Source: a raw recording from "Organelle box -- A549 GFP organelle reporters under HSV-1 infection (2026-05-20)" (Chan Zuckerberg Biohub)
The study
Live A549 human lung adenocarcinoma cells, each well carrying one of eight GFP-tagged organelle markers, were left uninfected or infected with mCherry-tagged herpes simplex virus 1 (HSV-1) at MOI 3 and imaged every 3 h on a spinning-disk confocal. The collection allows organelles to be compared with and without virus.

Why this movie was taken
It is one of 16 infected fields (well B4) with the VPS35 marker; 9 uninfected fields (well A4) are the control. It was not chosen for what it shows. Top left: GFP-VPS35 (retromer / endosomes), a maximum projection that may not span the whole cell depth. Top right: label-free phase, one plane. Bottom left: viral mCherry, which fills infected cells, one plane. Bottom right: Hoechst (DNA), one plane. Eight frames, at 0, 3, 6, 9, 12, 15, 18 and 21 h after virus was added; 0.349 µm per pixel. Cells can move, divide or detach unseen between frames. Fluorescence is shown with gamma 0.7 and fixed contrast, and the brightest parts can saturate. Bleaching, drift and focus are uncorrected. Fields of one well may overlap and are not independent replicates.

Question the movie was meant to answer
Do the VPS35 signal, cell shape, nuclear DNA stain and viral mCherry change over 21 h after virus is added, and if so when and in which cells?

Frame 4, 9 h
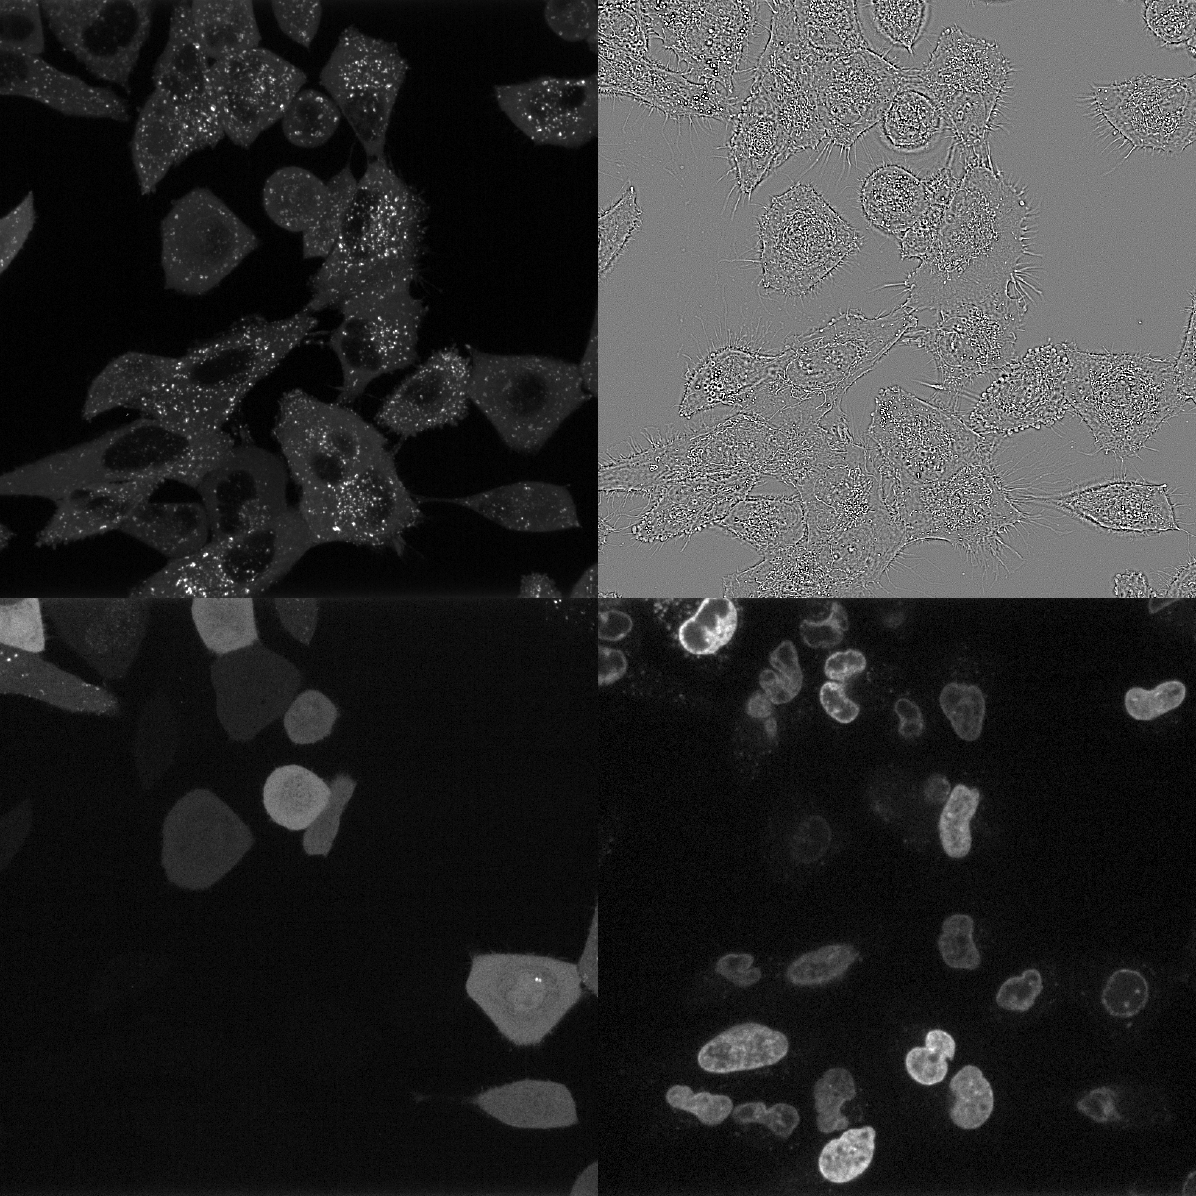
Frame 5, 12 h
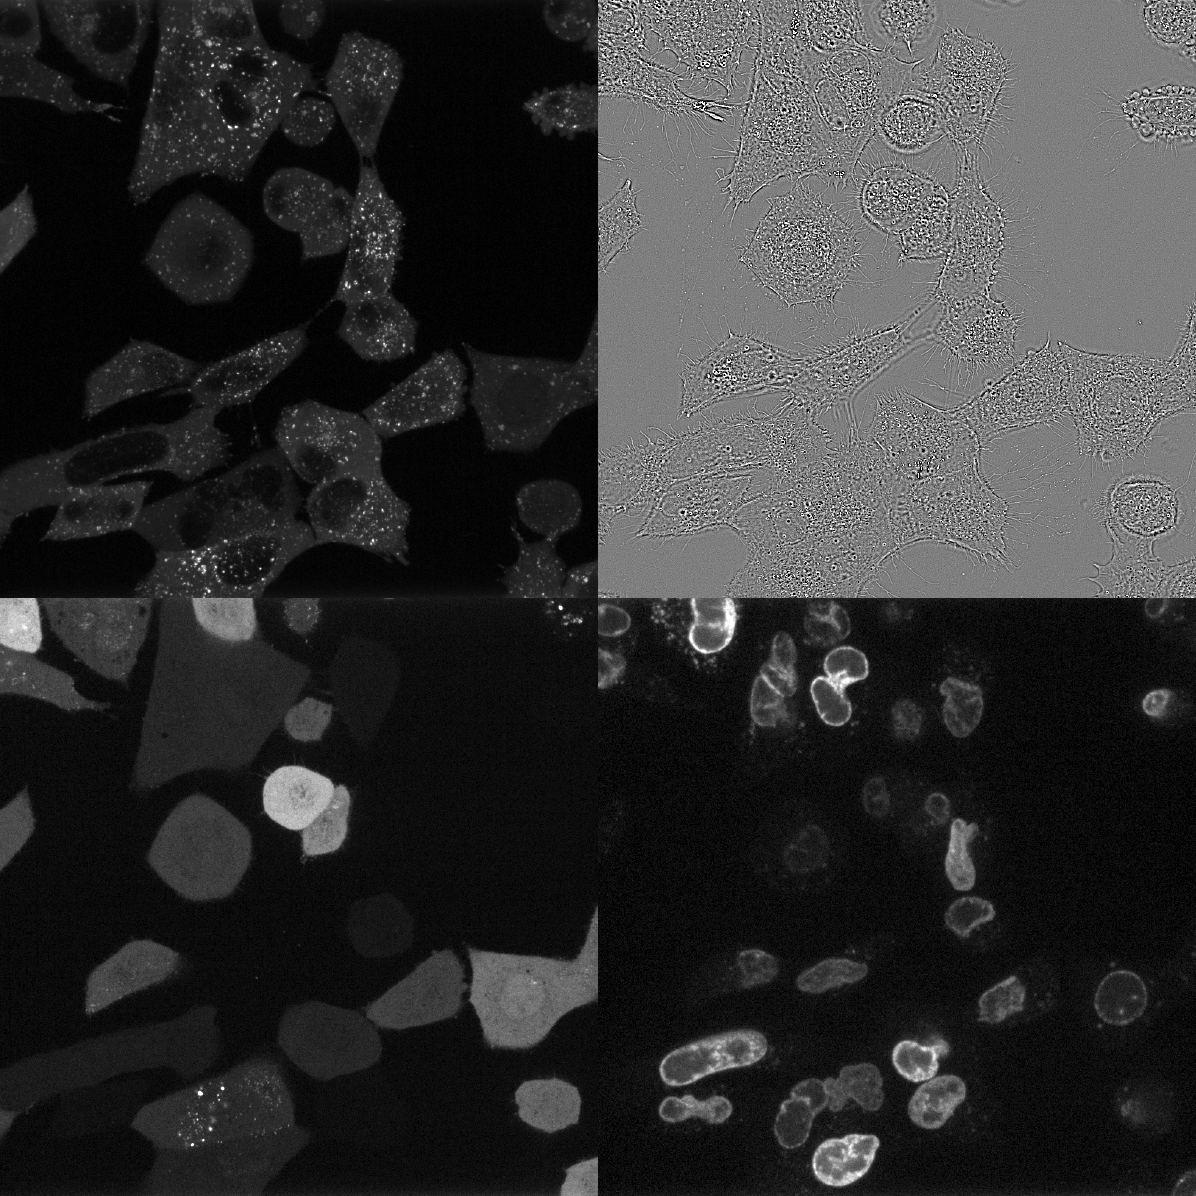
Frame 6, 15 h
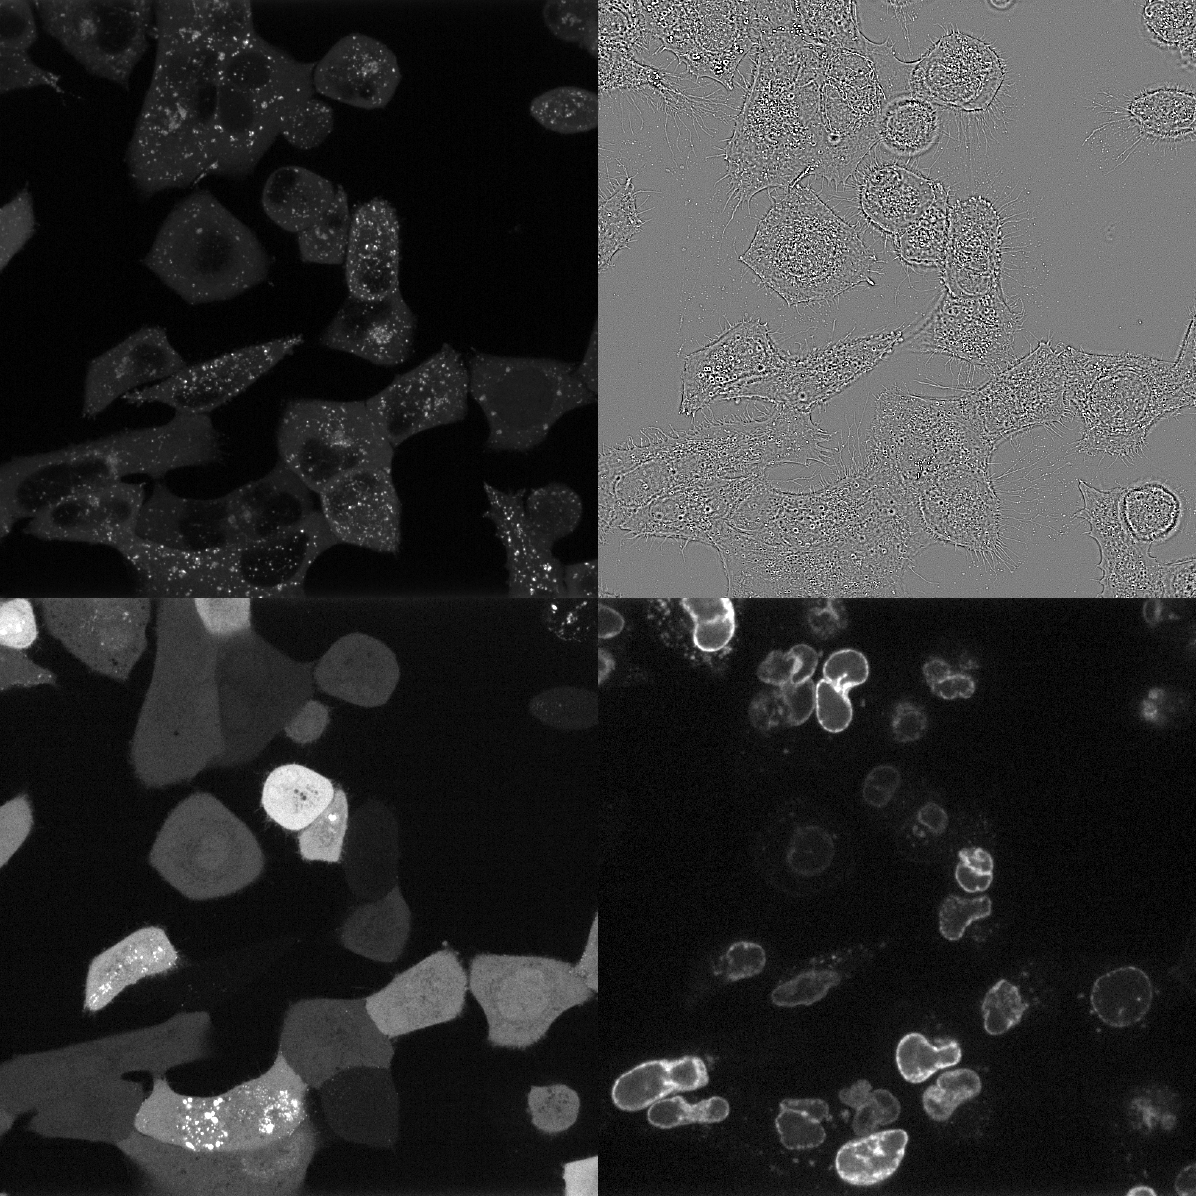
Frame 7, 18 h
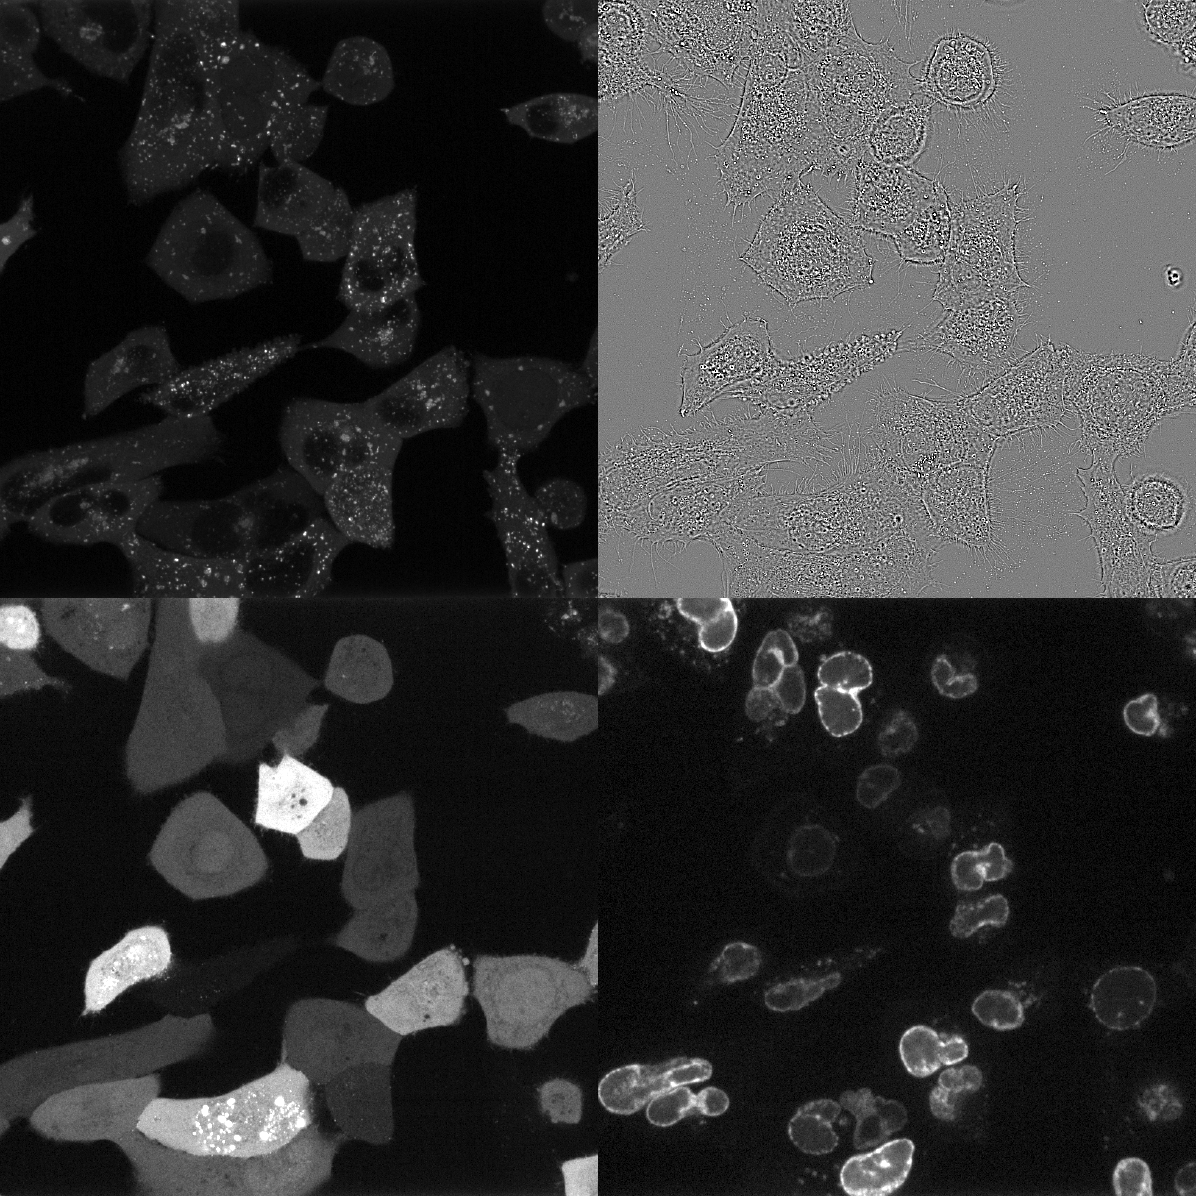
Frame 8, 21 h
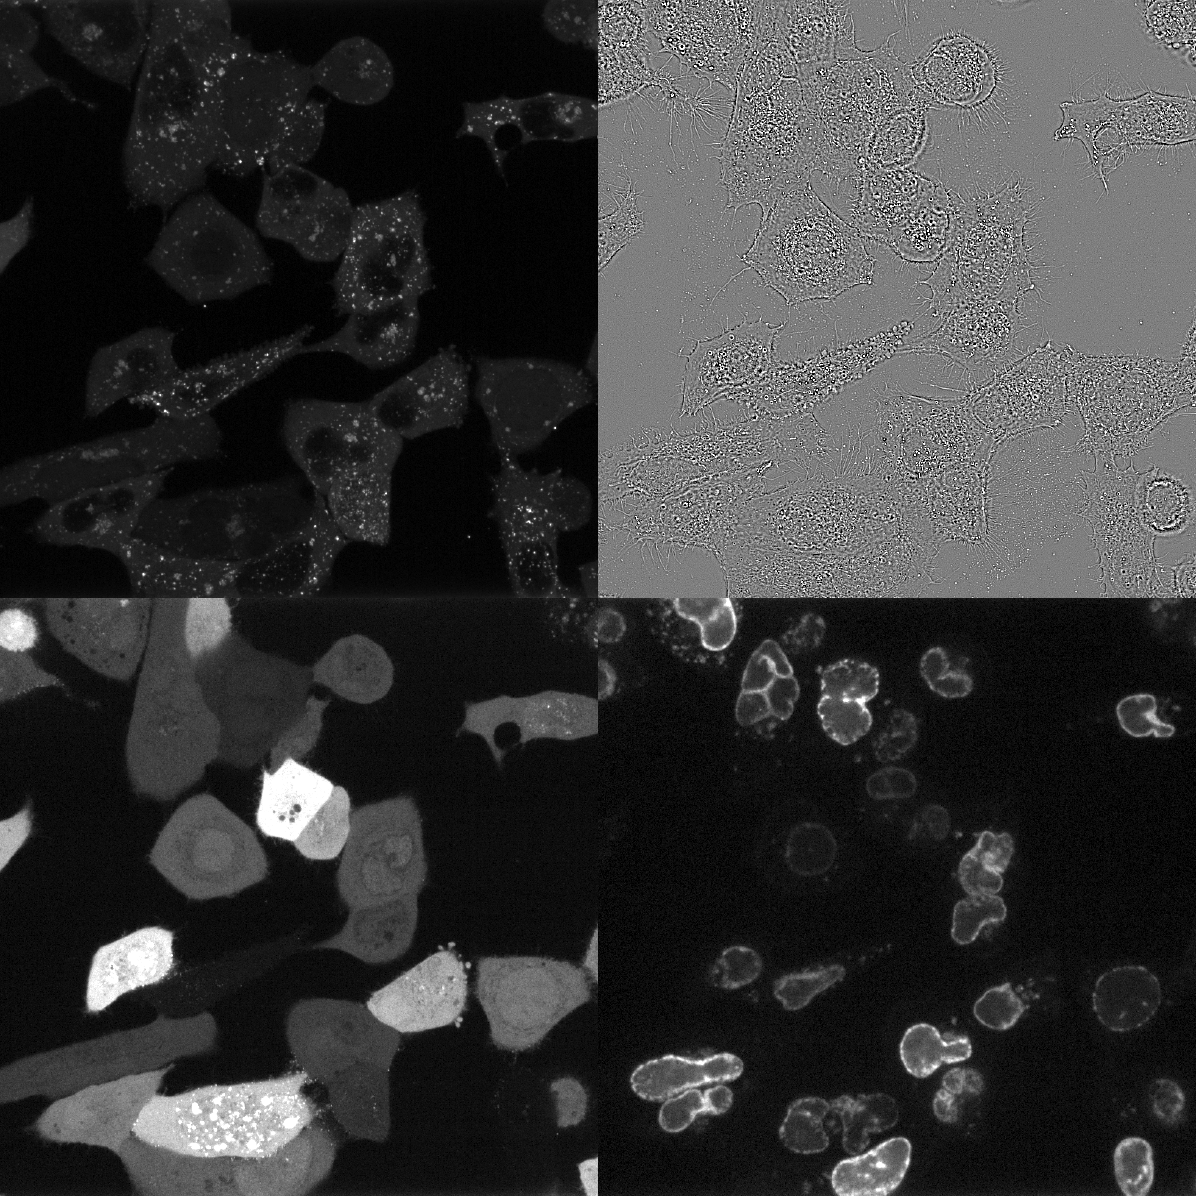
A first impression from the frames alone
Viral mCherry appears as nuclear foci from its first clear detection in one cell, and the foci coarsen and persist. The bottom cell has no clear mCherry at 9 h. By 12 h it has bright foci within its two nuclear regions while its diffuse signal is still modest. The foci become brighter, larger and rounder through 21 h. Most neighbours stay diffuse, including cells that started earlier, so the foci do not simply follow time or total expression. HSV-1 replication compartments and capsid assembly sites are nuclear, and some fluorescent capsid fusions are known to aggregate there. Growth into fewer, rounder foci would suit fusing condensates, continued accumulation or aggregates. The tagged protein is not stated.

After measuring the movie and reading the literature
Viral red dots over two nuclei, later spreading
In one herpes-infected body that probably formed when two cells merged, the virus-encoded red protein first appears at 12 h with its brightest dots over the nuclei; the dots enlarge by 15 h but do not become fewer, and later many lie outside the nuclei.

Herpes simplex virus remodels the nucleus in which it replicates, and fluorescent virus proteins can cluster there. The first reader reported nuclear mCherry foci that coarsen in one large cell.

What cannot be settled comes first. mCherry and Hoechst are single planes, the tagged protein is not named, and frames are 3 h apart. So depth, identity and fusion of foci are untested.

The foci themselves are real. The area is at background at 9 h. At 12 h diffuse mCherry is weak, yet 27 of 29 brighter foci lie over the two nuclei, which make up 57% of the body. With dim foci it is 52 of 74. Simple counting favours enrichment (p 0.0001 and 0.015), but moving the whole cloud of foci about the cell gives p 0.05 and 0.30. By intensity, 95% of the focus signal lies over nuclei. Two uninfected movies have no foci in 16 frames.

From 12 to 15 h the foci enlarge: coverage rises from 10 to 41% of the left nucleus and from 1 to 34% of the right. After that the account fails. The left-nucleus count is 21, 31, 28, 30, so foci do not become fewer; coverage is flat; large foci are not rounder. By 21 h 59 of 117 are over nuclei, just what area predicts. Saturation and a rising diffuse signal limit all size and brightness readings after 12 h.

The 'cell' was probably two. At 6 and 9 h VPS35 shows two bodies with a gap and border, and from 12 h one outline. Diffuse mCherry is equal on both sides, but 2 of 9 separate neighbouring pairs also match closely, so the lost border carries the inference.

Foci of some kind occur in all three other infected fields, from one well. Enrichment over nuclei does not generalise: of 8 other cells measured, 1 exceeded the area expectation, and not in the stricter test. The foci match neither VPS35 nor phase granules, and their match to Hoechst is too weak to use.

The leading reading is nuclear aggregates or assembly clusters of a virus-encoded mCherry protein, about even odds, with cytoplasmic bodies near the nucleus as the main rival. Nuclear aggregates of VP26-tagged HSV-1 are published, and vary with tag, cell type and time; ICP4 foci also go from nucleus to cytoplasm. What remains new is one live example in A549 cells. The left nucleus led in focus brightness, not in number, which is a lead from one pair only.

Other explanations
1. Cytoplasmic bodies (lysosomes, vesicles, virus-assembly sites) above, below or beside the nucleus: about 30% as the main explanation, and likely for many of the 18-21 h dots. For: 22 of 74 foci are off the nuclei already at 12 h, 58 of 117 at 21 h; several other cells have foci mostly beside nuclei, e.g. 4 of 54 over nuclei in one. Against: 27 of 29 brighter foci over nuclei at 12 h; no match with VPS35 or phase granules.
2. Replication compartments marked by the reporter: about 10%. For: nuclear, time of onset. Against: published compartments fall in number as they merge; here the left-nucleus count does not fall.
3. Liquid condensates that fuse (a mechanism, may overlap with the main reading): about 10%. For: enlargement from 12 to 15 h. Against: no fall in number; 3 h frames cannot show fusion.
4. Bleed-through or display artefact as the cause of the foci: under 5%. Absent in 2 uninfected movies; no match with GFP or Hoechst; at 12 h only 11% of focus pixels saturate (fixed threshold). But gamma, fixed contrast and saturation do inflate apparent size and hide shape from 15 h.
5. Two overlapping cells instead of fusion: about 25%. For: 2 of 9 separate neighbouring pairs also match in brightness. Against: the border is lost in GFP and mCherry and levels agree through four frames.

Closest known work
Nearest, PMC3432071 (opened): HSV-1 with fluorescent VP26 forms nuclear aggregates that depend on tag, cell type and time (25% of nuclei at 6 h and 70% by 10 h for one GFP strain; some by 12 h even without a tag on VP26); they often lack capsids, and cytoplasmic dots occur. Same: bright irregular foci over nuclei in a subset of cells. Differs: Vero cells, fixed, known tag; here live A549, unknown tag, large cell-filling signal.
PMC8123221 (opened): EYFP-ICP4 replication compartments merge; number falls and area rises from 6 to 9 h. Differs: number does not fall here.
PMC6570482 (opened): ICP4 goes from diffuse nuclear to nuclear foci to added cytoplasmic foci, with large cell-to-cell variation. Similar order, different and named protein.
Seen as abstracts only: PMC2913958, PMC12716837, PMC8673650, PMC2752995, PMC12262588, PMC12204162, PMC13556964.
Left as new: only one live A549 example in which foci enlarge over nuclei and later spread, in a body probably made by fusion.

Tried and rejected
Whole-field focus counts were kept only for presence or absence, because cell edges are counted. Relative-threshold counts at 18 and 21 h were rejected because background and saturation hide foci. Focus density per cytoplasm area overstated enrichment, since it left out the rim around nuclei; replaced by area-matched tests. Claim that all infected fields show nuclear foci: withdrawn after a check. Hoechst enrichment in foci (1.3-1.5 fold) was not kept, being at the edge of its null. Match with phase vesicles: tested, absent. Equal mCherry as proof of fusion: weakened by 2 of 9 control pairs. First crops of other fields partly missed the cells, repeated in a check. Automated outlines of the other cells may include edges of neighbours, so their counts are approximate.

